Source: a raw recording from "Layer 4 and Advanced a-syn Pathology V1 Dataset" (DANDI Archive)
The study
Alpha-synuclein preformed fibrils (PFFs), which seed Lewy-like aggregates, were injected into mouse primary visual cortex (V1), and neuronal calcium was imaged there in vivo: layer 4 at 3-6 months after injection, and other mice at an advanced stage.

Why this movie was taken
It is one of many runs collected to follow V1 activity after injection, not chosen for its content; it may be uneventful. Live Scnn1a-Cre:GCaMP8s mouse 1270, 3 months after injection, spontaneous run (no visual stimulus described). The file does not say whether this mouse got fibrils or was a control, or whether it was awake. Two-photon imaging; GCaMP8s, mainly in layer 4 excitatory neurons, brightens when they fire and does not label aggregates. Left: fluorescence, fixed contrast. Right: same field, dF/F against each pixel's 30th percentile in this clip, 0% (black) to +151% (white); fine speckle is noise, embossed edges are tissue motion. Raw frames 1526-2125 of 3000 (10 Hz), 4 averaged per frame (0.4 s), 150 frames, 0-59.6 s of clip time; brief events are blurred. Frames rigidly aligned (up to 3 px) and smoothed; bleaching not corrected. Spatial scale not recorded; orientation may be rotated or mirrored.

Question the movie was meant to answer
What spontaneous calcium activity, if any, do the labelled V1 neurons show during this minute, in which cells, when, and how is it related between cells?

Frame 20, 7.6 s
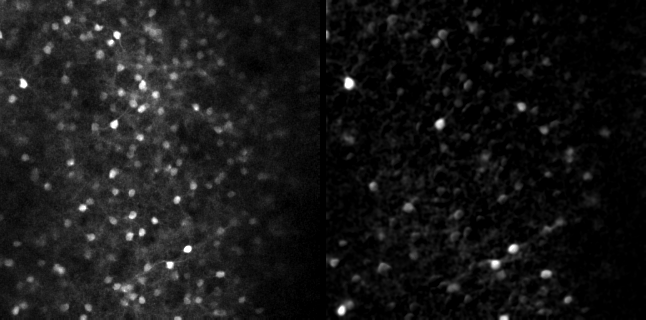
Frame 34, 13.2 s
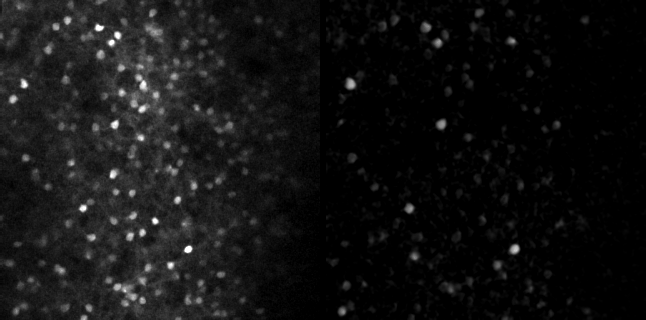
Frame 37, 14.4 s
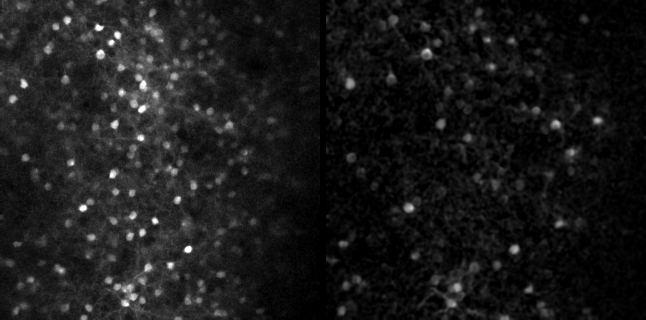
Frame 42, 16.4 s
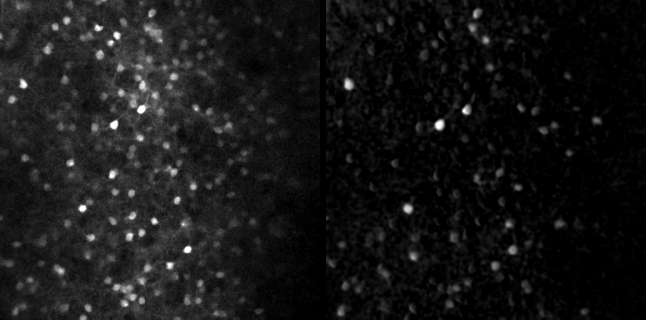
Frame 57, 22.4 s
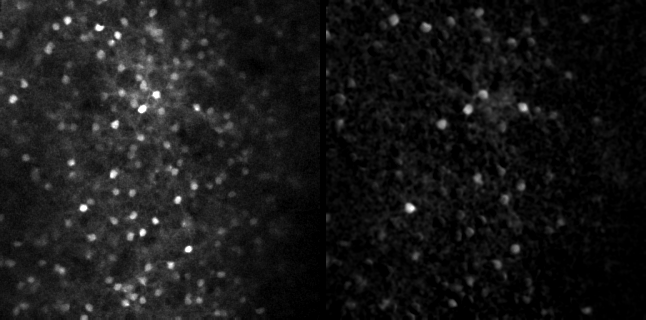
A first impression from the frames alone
About a dozen scattered neurons rise together within about 0.4 s, with a diffuse rise, in fairly steady tissue. Seen: at 14.0-14.4 s many filled somata brighten together with a tissue-wide haze, most others stay dim, and the group then decays instead of staying as a step. An earlier note counted 12 of 118 tracked somata, more than shuffled timing gave. Known: spontaneous V1 activity can recruit small ensembles through shared thalamic, recurrent or arousal drive. Inference: this is the clip's best candidate for a real ensemble event, because elsewhere onsets are mostly staggered and joint rises coincide with more movement. An axial shift could still contribute.

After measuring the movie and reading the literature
A modest, ordinary burst of co-active V1 cells
Around 14 seconds, six scattered neurons in a mouse's visual cortex (ten on a looser criterion) really do light up nearly together and fade over seconds, but this is barely more than chance predicts and larger joint rises happen in the same minute, so it looks like everyday spontaneous activity.

Tests that limit the claim come first. Six of 174 somata start together in frame 37 by the strict criterion, ten by the lenient one. Against circularly shifted traces six is borderline (p about 0.08), and p moves between 0.045 and 0.23 with the weight given to neuropil subtraction. After regression on motion, focus and background five remain, again p about 0.08. Raw 10 Hz frames, behaviour and a z-stack were not available. So a genuine ensemble is not established.

What is seen. At 14.0-14.4 s a pair of cells at the lower margin, one at upper left, one at upper centre and two right of centre brighten. All six are convincing calcium transients: every core pixel rises, peaks are 0.34-0.99 dF/F, half-decays are 0.8-3.6 s, and all six survive full neuropil subtraction. Neurites near the lower-margin cells light up. The field is displaced by only 0.12 px. Non-responding somata rise 4% while local neuropil rises 9%, which does not fit a uniform gain change. The haze is real, 6-15% in every tile, but it climbs out of a dip and such swings recur. Whether it is neurite activity or optical is not settled. A small focus change could still add to the weakest cells.

Is it special? No. More cells rise at frames 90-91 (38), 123 (35) and 74 (30) than at 37 (28), although those moments have somewhat more displacement. The number of rising cells follows the shared background (rho 0.55) and not displacement (rho -0.02). Part of this coupling is contamination: it falls to 0.39 with heavy subtraction, while staying above shifted controls. Joint onsets beat chance in four of five other clips before regression but only two of five after it. The whole pattern does not return within the minute; a three-cell overlap with frame 59 was picked afterwards and is weak. The detector recovers 11 of 12 injected half-amplitude events, so a large joint event would not have been missed.

Processing. Four-frame averaging can merge onsets up to 0.4 s apart, so synchrony is known only to 0.4-0.8 s. Averaging and alignment could not create filled cells that decay over seconds.

Reading. An ordinary spontaneous fluctuation with sparse recruitment (about 65%), chance coincidence next (about 25%). Its drive is untested. Spontaneous co-active groups in mouse visual cortex are well documented (PMC8376248), leaving nothing new beyond a weak layer 4 instance. Fibril-seeded cortex showed raised correlations with whisking and not in stationary periods (PMC8643497). With injection status unknown, nothing here bears on alpha-synuclein. The record reports no activity result and no linked paper was found.

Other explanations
1. Chance coincidence of independent transients, about 0.25. For: strict p about 0.08 and sensitive to neuropil weight. Against: lenient count at the 99th percentile of its null, concurrent background rise.
2. Axial shift creating most of the joint rise, about 0.05. For: scatter among 24 quiet cells is raised (85th percentile), and frame-36 onsets drop from 7 to 0 after regression. Against: 28 up and 2 down, stable image agreement, neurites lit, decays lasting seconds and differing between cells. No z-stack or raw frames were available, so focus change is not excluded for the weak members.
3. Neuropil contamination or illumination change, about 0.03 for the six core cells. Against: 6 of 6 survive full subtraction, non-responders rise only 4%. It probably explains some of the haze and weakest cells.
4. Fibril-induced hypersynchrony, about 0.02; untestable, injection status unknown.

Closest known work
PMC8376248 (opened by passages), Long-term stability of cortical ensembles: the nearest. Same: two-photon calcium imaging of mouse visual cortex, spontaneous co-active groups judged against circular-shift surrogates. Differs: layer 2/3, awake mice, 5-min sessions, ensembles defined by repeated similar co-activity. Left as new here: nothing beyond one more, weaker instance in a layer 4 recording.

PMC8643497 (opened by passages), striatal a-syn fibril seeding. Same: in vivo two-photon cortical imaging after fibrils, correlations against circular shift. Differs: somatosensory layer 2/3 at 9 months; correlations did not differ from control in stationary periods and rose with whisking. Injection status and behaviour are unknown here.

PMC6971207 (search abstract only): calcium imaging of layer 4 excitatory cells in mouse V1, about visual plasticity.

PMC4338011 (search abstract only): spontaneous pair correlations in mouse V1 rise under anaesthesia; brain state is unknown here.

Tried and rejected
- Lateral motion as the cause: displacement at the 9th percentile, tile displacement 0.05 px.
- Global gain: rejected, non-responders 4% versus neuropil 9%.
- Recurrence of the whole pattern: not found; overlap with frames 74, 90, 123 and 149 at chance.
- Spatial clustering: nearest-neighbour p=0.2, mean pair distance p=0.78.
- Same cells in the mouse's other spontaneous run: fields do not match (registration r=0.09), not testable.
- Regression as a decisive test: it also weakens injected events, so failure is not proof of artefact.
- Could not be run: 10 Hz analysis of all 3000 raw frames, behaviour, z-stack, injection status.
- Processing: averaging four raw frames can merge onsets up to 0.4 s apart into one frame, so finer synchrony is untested; a 60 s excerpt cannot show whether the event is rare; alignment and smoothing could not make filled, decaying somata.

